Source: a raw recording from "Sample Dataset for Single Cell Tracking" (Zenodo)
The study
The dataset is for testing scripts that follow single cultured human cells and their descendants by live imaging, then link each track to repeated staining of the same cells after fixation.

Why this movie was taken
It is the live part of the sample data, one field (well B02, field 9), not chosen for any event. Green is PCNA-mEmerald (DNA replication factor); magenta is 53BP1-mScarlet (DNA damage marker); overlap looks white. Markers are inferred from folder names and the lab's paper, which tags both endogenously. The cell line is unrecorded, probably U-2 OS (the lab also uses RPE-1). Widefield, 20x, 37 C, single plane; 113 frames, 30 min apart, 0 to 56 h; field 663 µm wide. Two acquisitions are joined: frames 1-17 (0-8 h) are labelled pre-treatment, frames 18-113 (8.5-56 h) post-treatment. Any treatment would fall between them; what it was, or whether this was an untreated control, is unknown. Background is subtracted, contrast is fixed and the brightest spots clip; bleaching is uncorrected. Whole-field jumps (e.g. frames 2, 18, 19) are probably plate positioning; faint diffuse magenta haze is residual background.

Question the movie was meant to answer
How do the PCNA and 53BP1 signals, and the number, shape and position of the cells, behave over time, and does anything differ between the two acquisitions?

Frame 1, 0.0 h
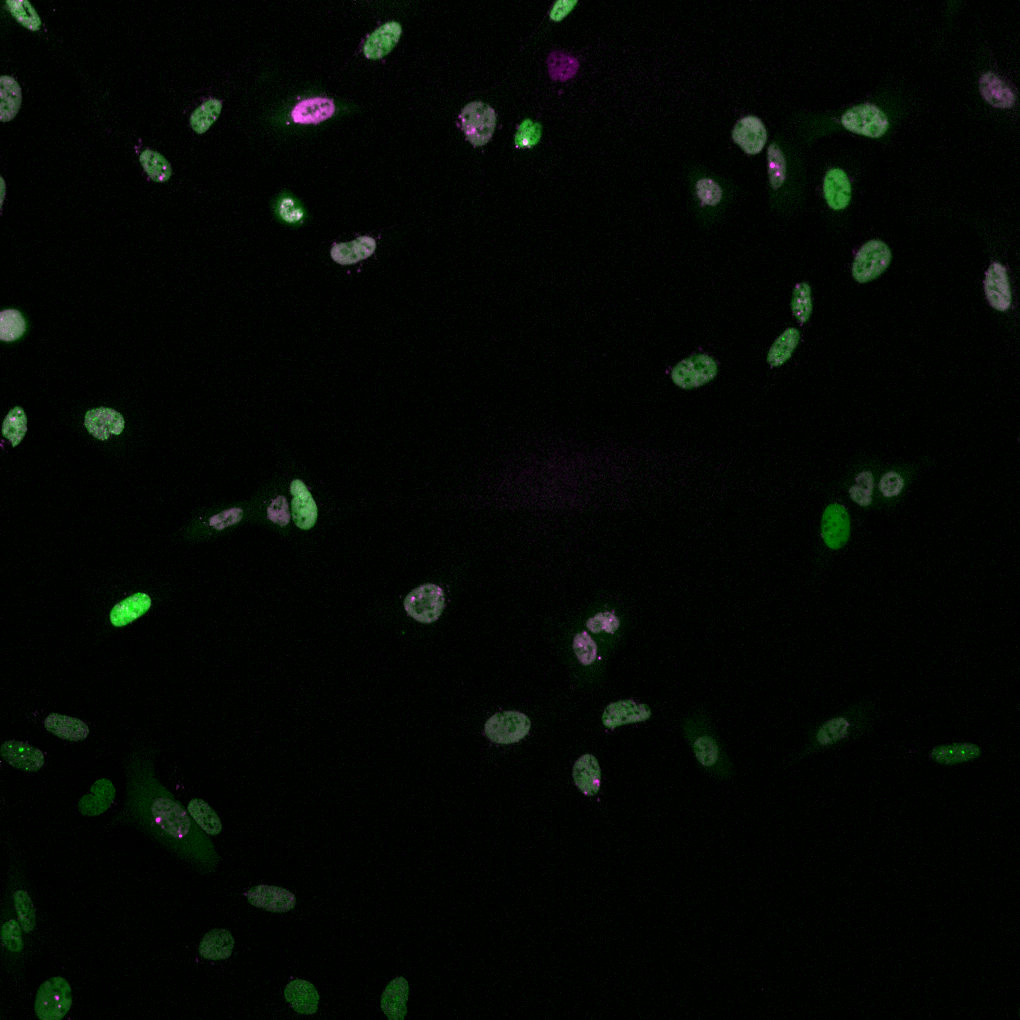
This is a sparse, probably unsynchronised culture of about 45 human cells, with two proteins reporting on the genome in each nucleus. PCNA is the sliding clamp that holds polymerases on DNA. It is known to be diffuse in G1 and G2 and to gather at replication sites in S phase, as many fine foci early and fewer, coarser ones late. 53BP1 collects on chromatin around double-strand breaks, and in G1 forms large bodies over lesions inherited from incomplete replication. Following both over time should show how each cell's cycle and damage history relate, and whether either shifts after 8 h.

The cells now occupy different states. A few nuclei carry discrete bright PCNA spots, suggesting mid-to-late S phase, while most are smoother or finely textured, which at 20x cannot separate early S from G1 or G2. One round cell at the left edge is filled with both markers, so it is probably in mitosis. Small neighbouring nuclei with weak PCNA and some in the cytoplasm are probably G1 sisters. One large, spread cell, also with cytoplasmic PCNA, holds two prominent 53BP1 foci, so damage exists before any treatment. Two compact, bright cells could be mitotic or dying. Expression varies widely: one nucleus shows 53BP1 almost without PCNA. 53BP1-channel specks outside nuclei are probably lysosomal or autofluorescent, not DNA damage.

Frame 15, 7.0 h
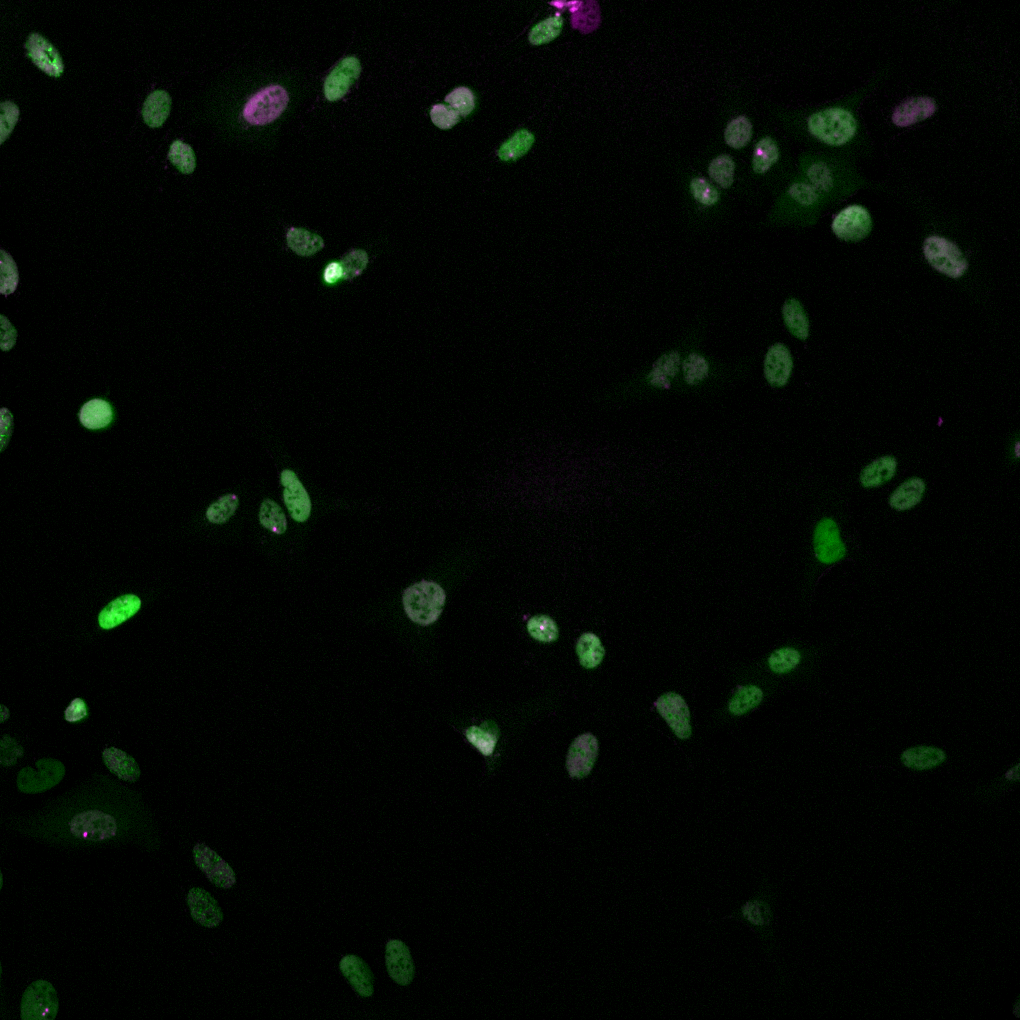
The culture is cycling before any treatment. At least five nuclei became close sister pairs, and an indented nucleus shows the route: its PCNA foci gave way to a smooth signal by 2.5 h as replication finished, G2 probably followed, and at 7 h the cell is round with PCNA spread through it, so it has probably just entered mitosis. Newborn sisters have weak nuclear PCNA, some of it cytoplasmic. Several older pairs have since gained nuclear PCNA, supporting the earlier G1 reading and suggesting progress toward S phase.

One pair born by 2.5 h developed distinct 53BP1 foci within hours, probably 53BP1 bodies over inherited lesions, since foci appear without any treatment.

Of the two compact cells noted at the start, one condensed by 2.5 h and stayed so, hence it is dying rather than mitotic, while the other became an ordinary elongated interphase nucleus. A lower-left nucleus has collapsed into bright fragments by 6 h, probably a further death. A lower-central nucleus loses its texture from about 6 h and the cell contracts and brightens at 7 h, which fits mitotic entry as well as death.

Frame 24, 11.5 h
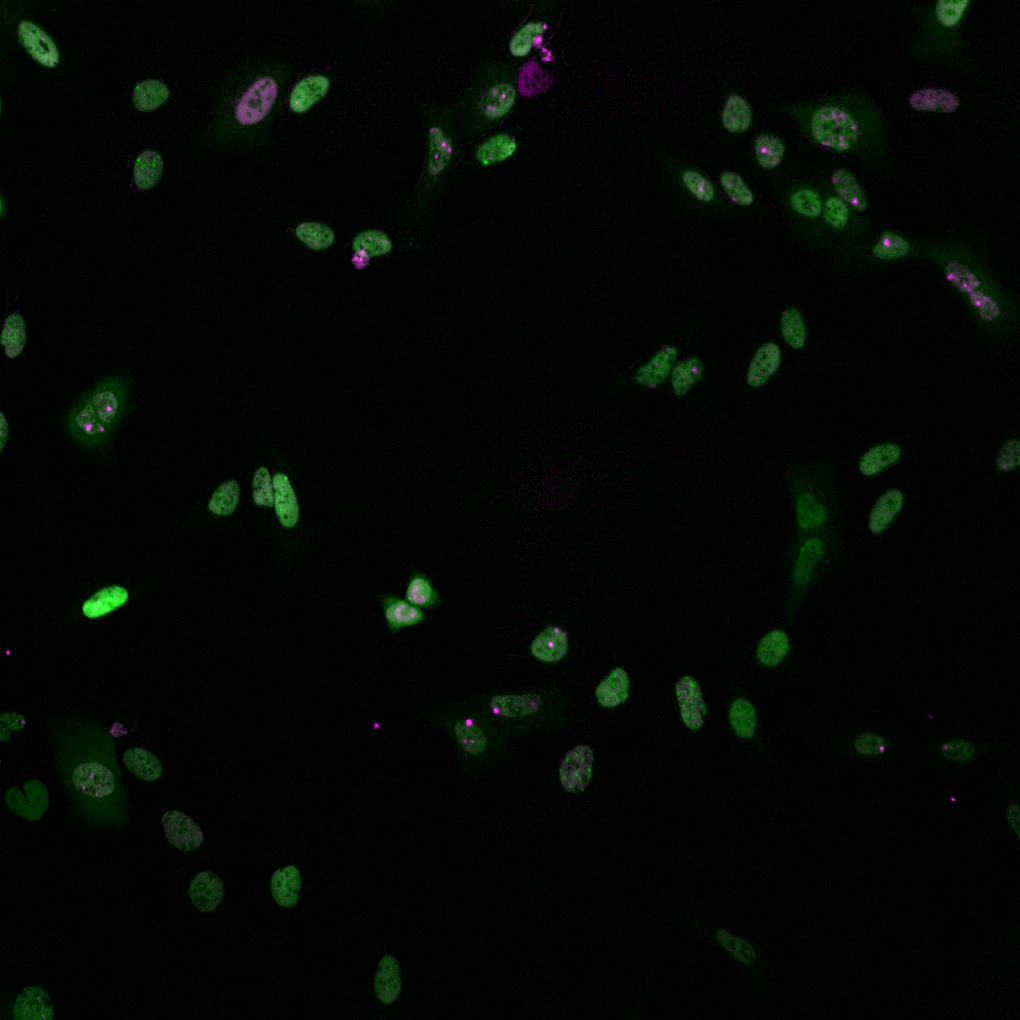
Cells keep entering and completing mitosis across the 8 h join, so nothing here suggests a cell-cycle block. At least six mothers divided: some by 8.5 h, one at the far right between 9 and 10 h after staying round for about an hour or more, and the large central nucleus between 11 and 11.5 h, having rounded only after 10.5 h. Newborns again show weak nuclear PCNA and cytoplasmic signal, while older pairs gain nuclear PCNA.

53BP1 foci emerge within hours in many daughters, fitting G1 bodies over inherited lesions; one weak-PCNA pair shows none. The far-right daughters are lumpy with several foci, perhaps after faulty segregation. Because daughters born by 8 h also form foci, treatment need not explain them. The cell round at 7 h pinches in two at 7.5 h, but its lobed nuclei then lie side by side with no visible boundary, so cytokinesis is delayed or failing. The large upper-right nucleus goes from a few 53BP1 foci to about ten by 11 h, without the PCNA pattern of replication.

The long-condensed cell lost PCNA abruptly between 8 and 8.5 h, probably through membrane rupture, leaving a 53BP1-channel remnant. The fragmented lower-left cell fades more gradually, by 9.5 h, leaving a similar remnant.

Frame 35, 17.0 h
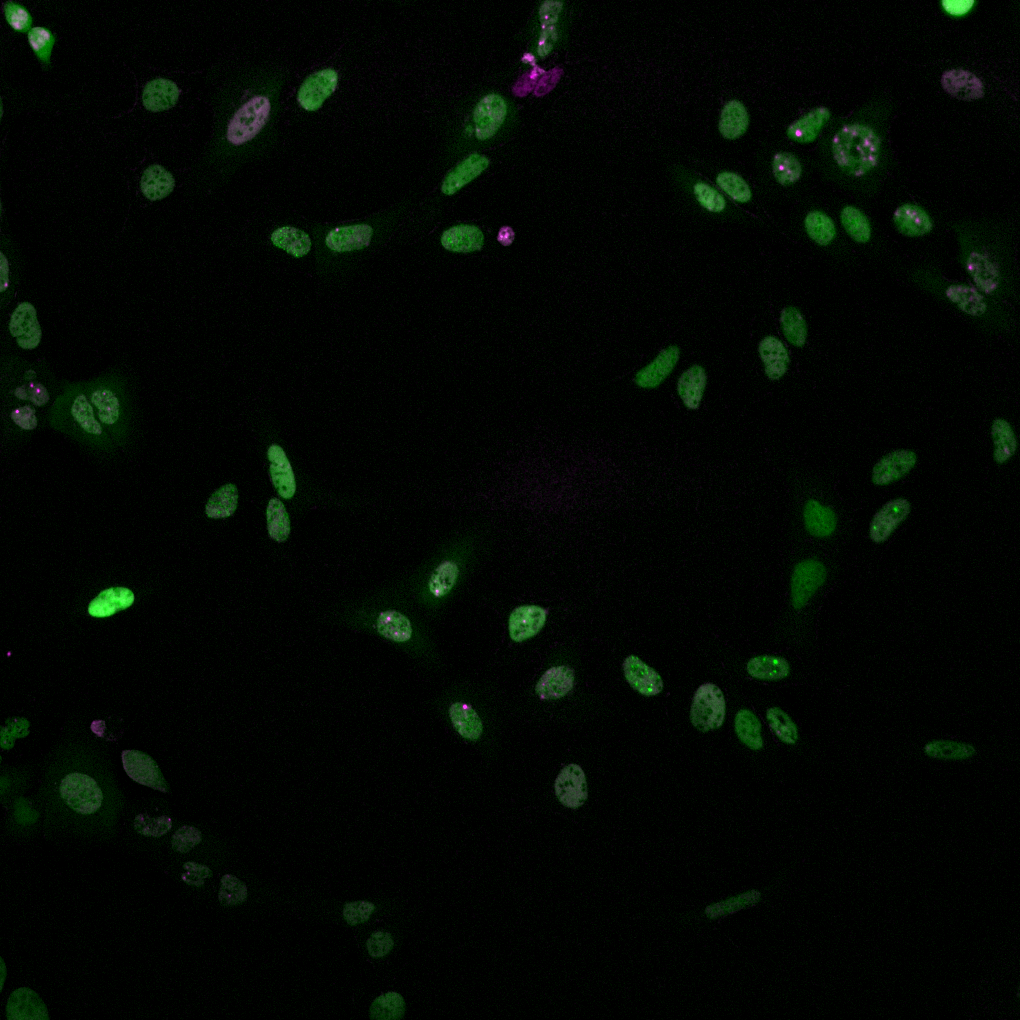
The central daughters show 53BP1 focus formation and decline within one G1. Foci appear in one sister by 12.5 h and in both by 14 h, then by 17 h are nearly gone from one and reduced to one main focus in the other, while nuclear PCNA rises. The right-centre pair and the two small far-right nuclei also lose foci as PCNA builds up. Elsewhere G1 bodies are known to dissolve in early-to-mid S phase [PMC5751214], but no replication foci here confirm that timing. One nucleus below the central pair keeps its focus, so resolution varies.

Mitosis continues: two lower-left neighbours, perhaps related, divide by 14.5 and 16.5 h and a third fills with PCNA at 17 h, a top-left cell divides, and a top-right cell is still round. New daughters at the left edge are lobed, suggesting missegregation. An upper-central nucleus with almost no PCNA signal rounds at 15.5 h and is two nuclei by 16 h; it divides like its neighbours, so it probably lacks the tag rather than PCNA itself.

Clear PCNA spots in several right-hand nuclei indicate ongoing S phase. The large upper-right nucleus reaches about 15 53BP1 foci by 15 h while it enlarges and its PCNA dims, without replication foci, so the source of its damage is unclear. The pair from the 7.5 h division shows a dark gap between its halves by 15.5 h, so cytokinesis was probably slow rather than failed.

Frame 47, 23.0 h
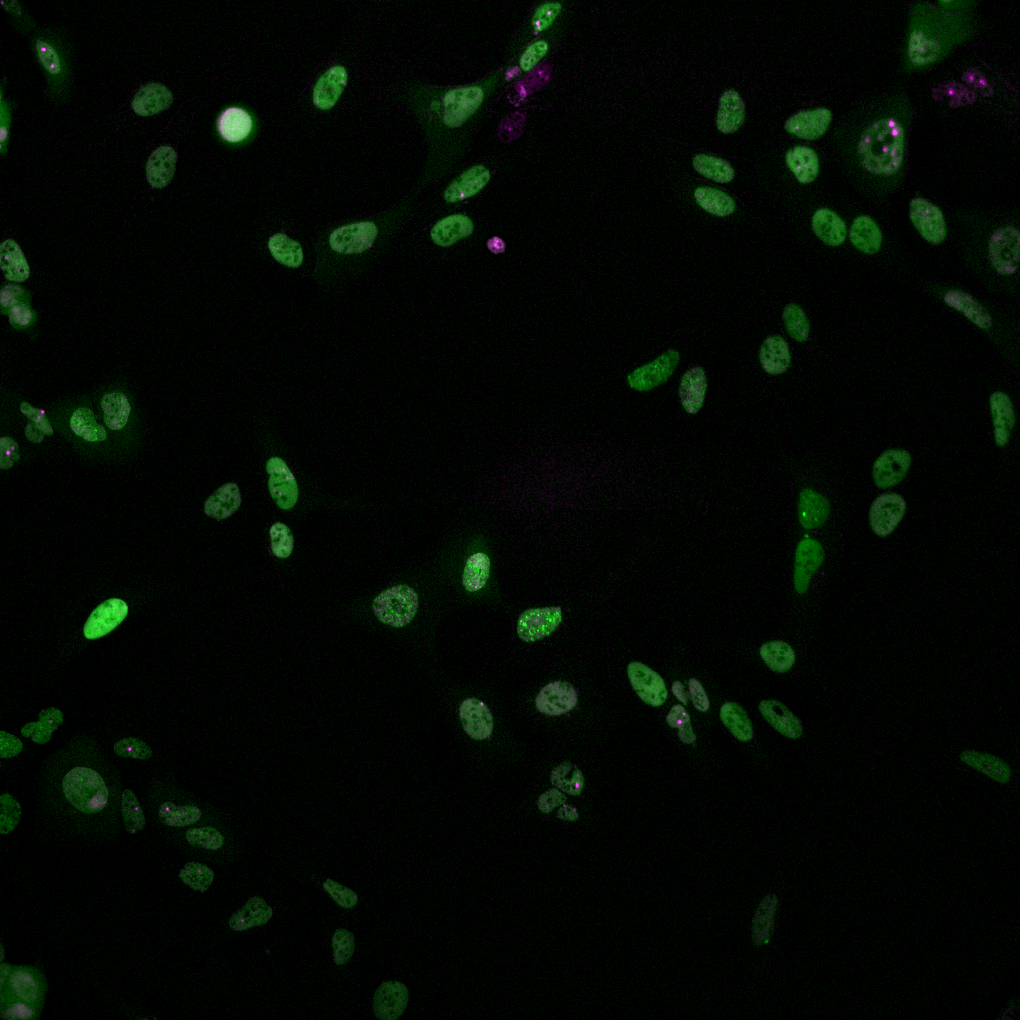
The central sisters are now in S phase about 9 to 11 h after birth: PCNA gathers into many fine foci by about 21 h in the lower sister and 23 h in the upper, after their 53BP1 foci had largely cleared. This supports G1 bodies dissolving around replication onset or early in S phase, as reported elsewhere [PMC5751214]. The nucleus below them differs: its focus persists through coarse PCNA foci at 21-22 h and only fades after these give way to smooth signal at 22.5 h, so its resolution was slow, not absent. Other nuclei leave S phase abruptly: several upper-left and right-hand nuclei show coarse PCNA foci that give way to smooth signal within about an hour, probably entering G2.

Mitosis continues, but its products are often abnormal. Two lower-central nuclei with relatively strong 53BP1 round and each split in two, at 18.5 and 20 h, yet the daughters re-form as clusters of small, unequal nuclear lobes, some with 53BP1 foci. The PCNA-poor top-right nucleus similarly rounds at 20.5 h and gives lobed daughters by 21 h. Division therefore completes while nuclei re-form badly, suggesting missegregation; the frequency of this after the join raises the possibility of a mitotic perturbation, without proving treatment.

The upper-left 53BP1-rich cell swells at 22 h and is round by 22.5 h, both markers filling it, consistent with mitotic entry.

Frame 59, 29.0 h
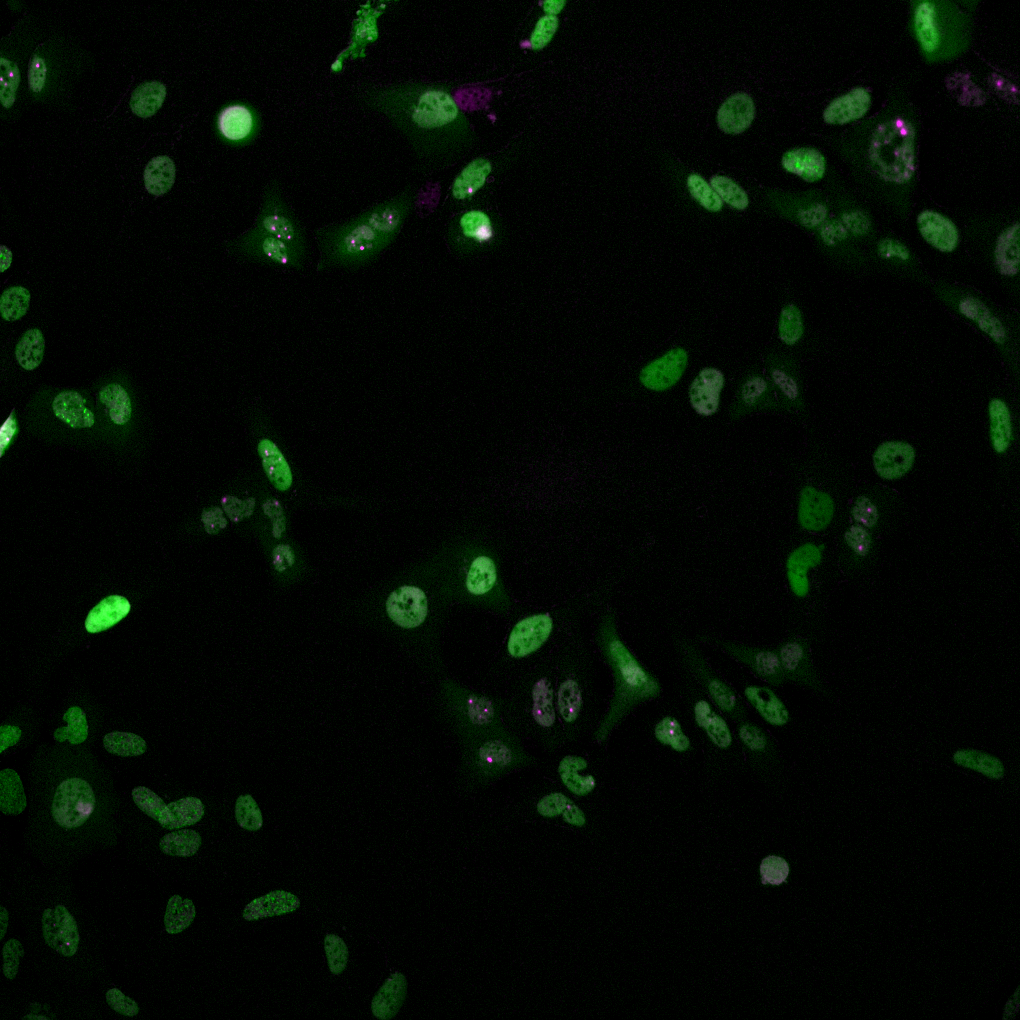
A wave of mitoses now sweeps the field: a dozen or more cells divide between 23 and 28 h, most staying round for an hour or two at most, which argues against a general cell-cycle block. Close neighbours, probably sisters, often divide near-synchronously, as at left-centre. Newborns again show weak nuclear and cytoplasmic PCNA, and many gain 53BP1 foci by 29 h, consistent with G1 bodies over inherited lesions. Most form paired nuclei, though the left-centre daughters are lobed.

Central PCNA foci give way to smooth signal at 24.5 h in the lower sister and by about 25.5 h in the upper, indicating S-phase completion. Several lower-left nuclei now carry fine PCNA foci, probably S phase, with few 53BP1 foci. The lower-central fragmented nuclei persist and gain PCNA, so abnormal division was not immediately lethal there. At the left edge, however, one of the lobed daughters born around 15 h collapses into bright, ragged material at 26.5 h, so it can be lethal within half a day.

The upper-left cell rounded by 22.5 h is still round, so it is probably arrested in mitosis or dying. Bright, ragged PCNA remains appear at the top by 25 h, probably a death. Below them, a 53BP1-channel remnant now abuts a living nucleus, so that bright patch need not be damage.

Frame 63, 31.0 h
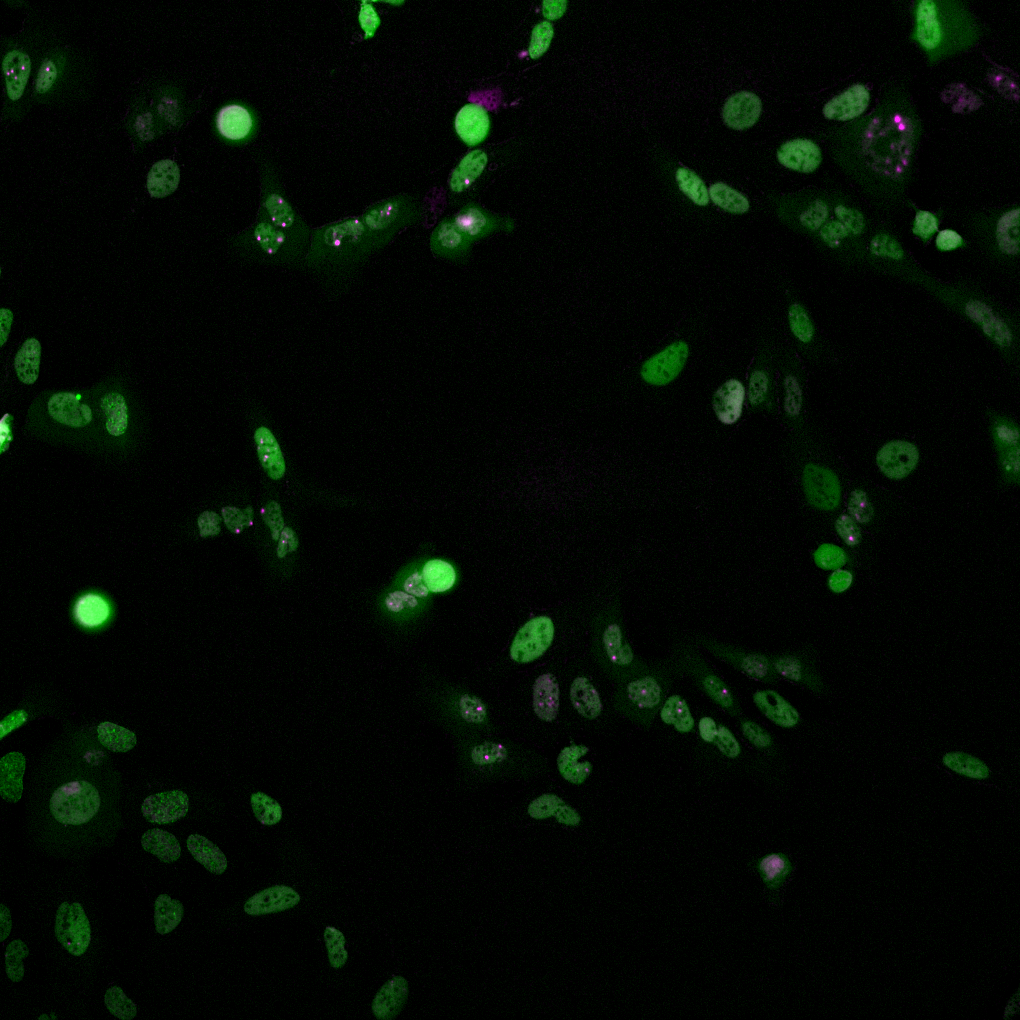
Mitosis remains frequent and fast. About seven mothers form daughters within this interval, and three more cells are round at 31 h, again arguing against a block. The spindle-shaped lower-central cell, with PCNA already spread through its cytoplasm at 29 h, probably after nuclear envelope breakdown, rounds at 29.5 h and is two cells by 30 h; its daughters show 53BP1 foci by 30.5–31 h. The central sisters born at 11–11.5 h reach mitosis about an hour apart: one is round at 30 h and has two nuclei by 30.5 h, the other rounds at 31 h. That implies a cycle of 19 h or slightly more, with about 5.5–6 h between loss of PCNA foci and rounding, a measure of G2.

Others leave S phase: an elongated lower-left nucleus and an upper-right nucleus replace PCNA foci with smooth signal. A lobed lower-left nucleus instead collapses into bright material at 30 h and loses its PCNA by 31 h, leaving 53BP1-channel residue, probably death by rupture.

The round lower-right cell becomes bilobed at 30.5 h, then resembles one small cell with concentrated 53BP1, possibly failed cytokinesis or overlapping daughters. The upper-left cell is still round after about 8.5 h, so arrested or dying.

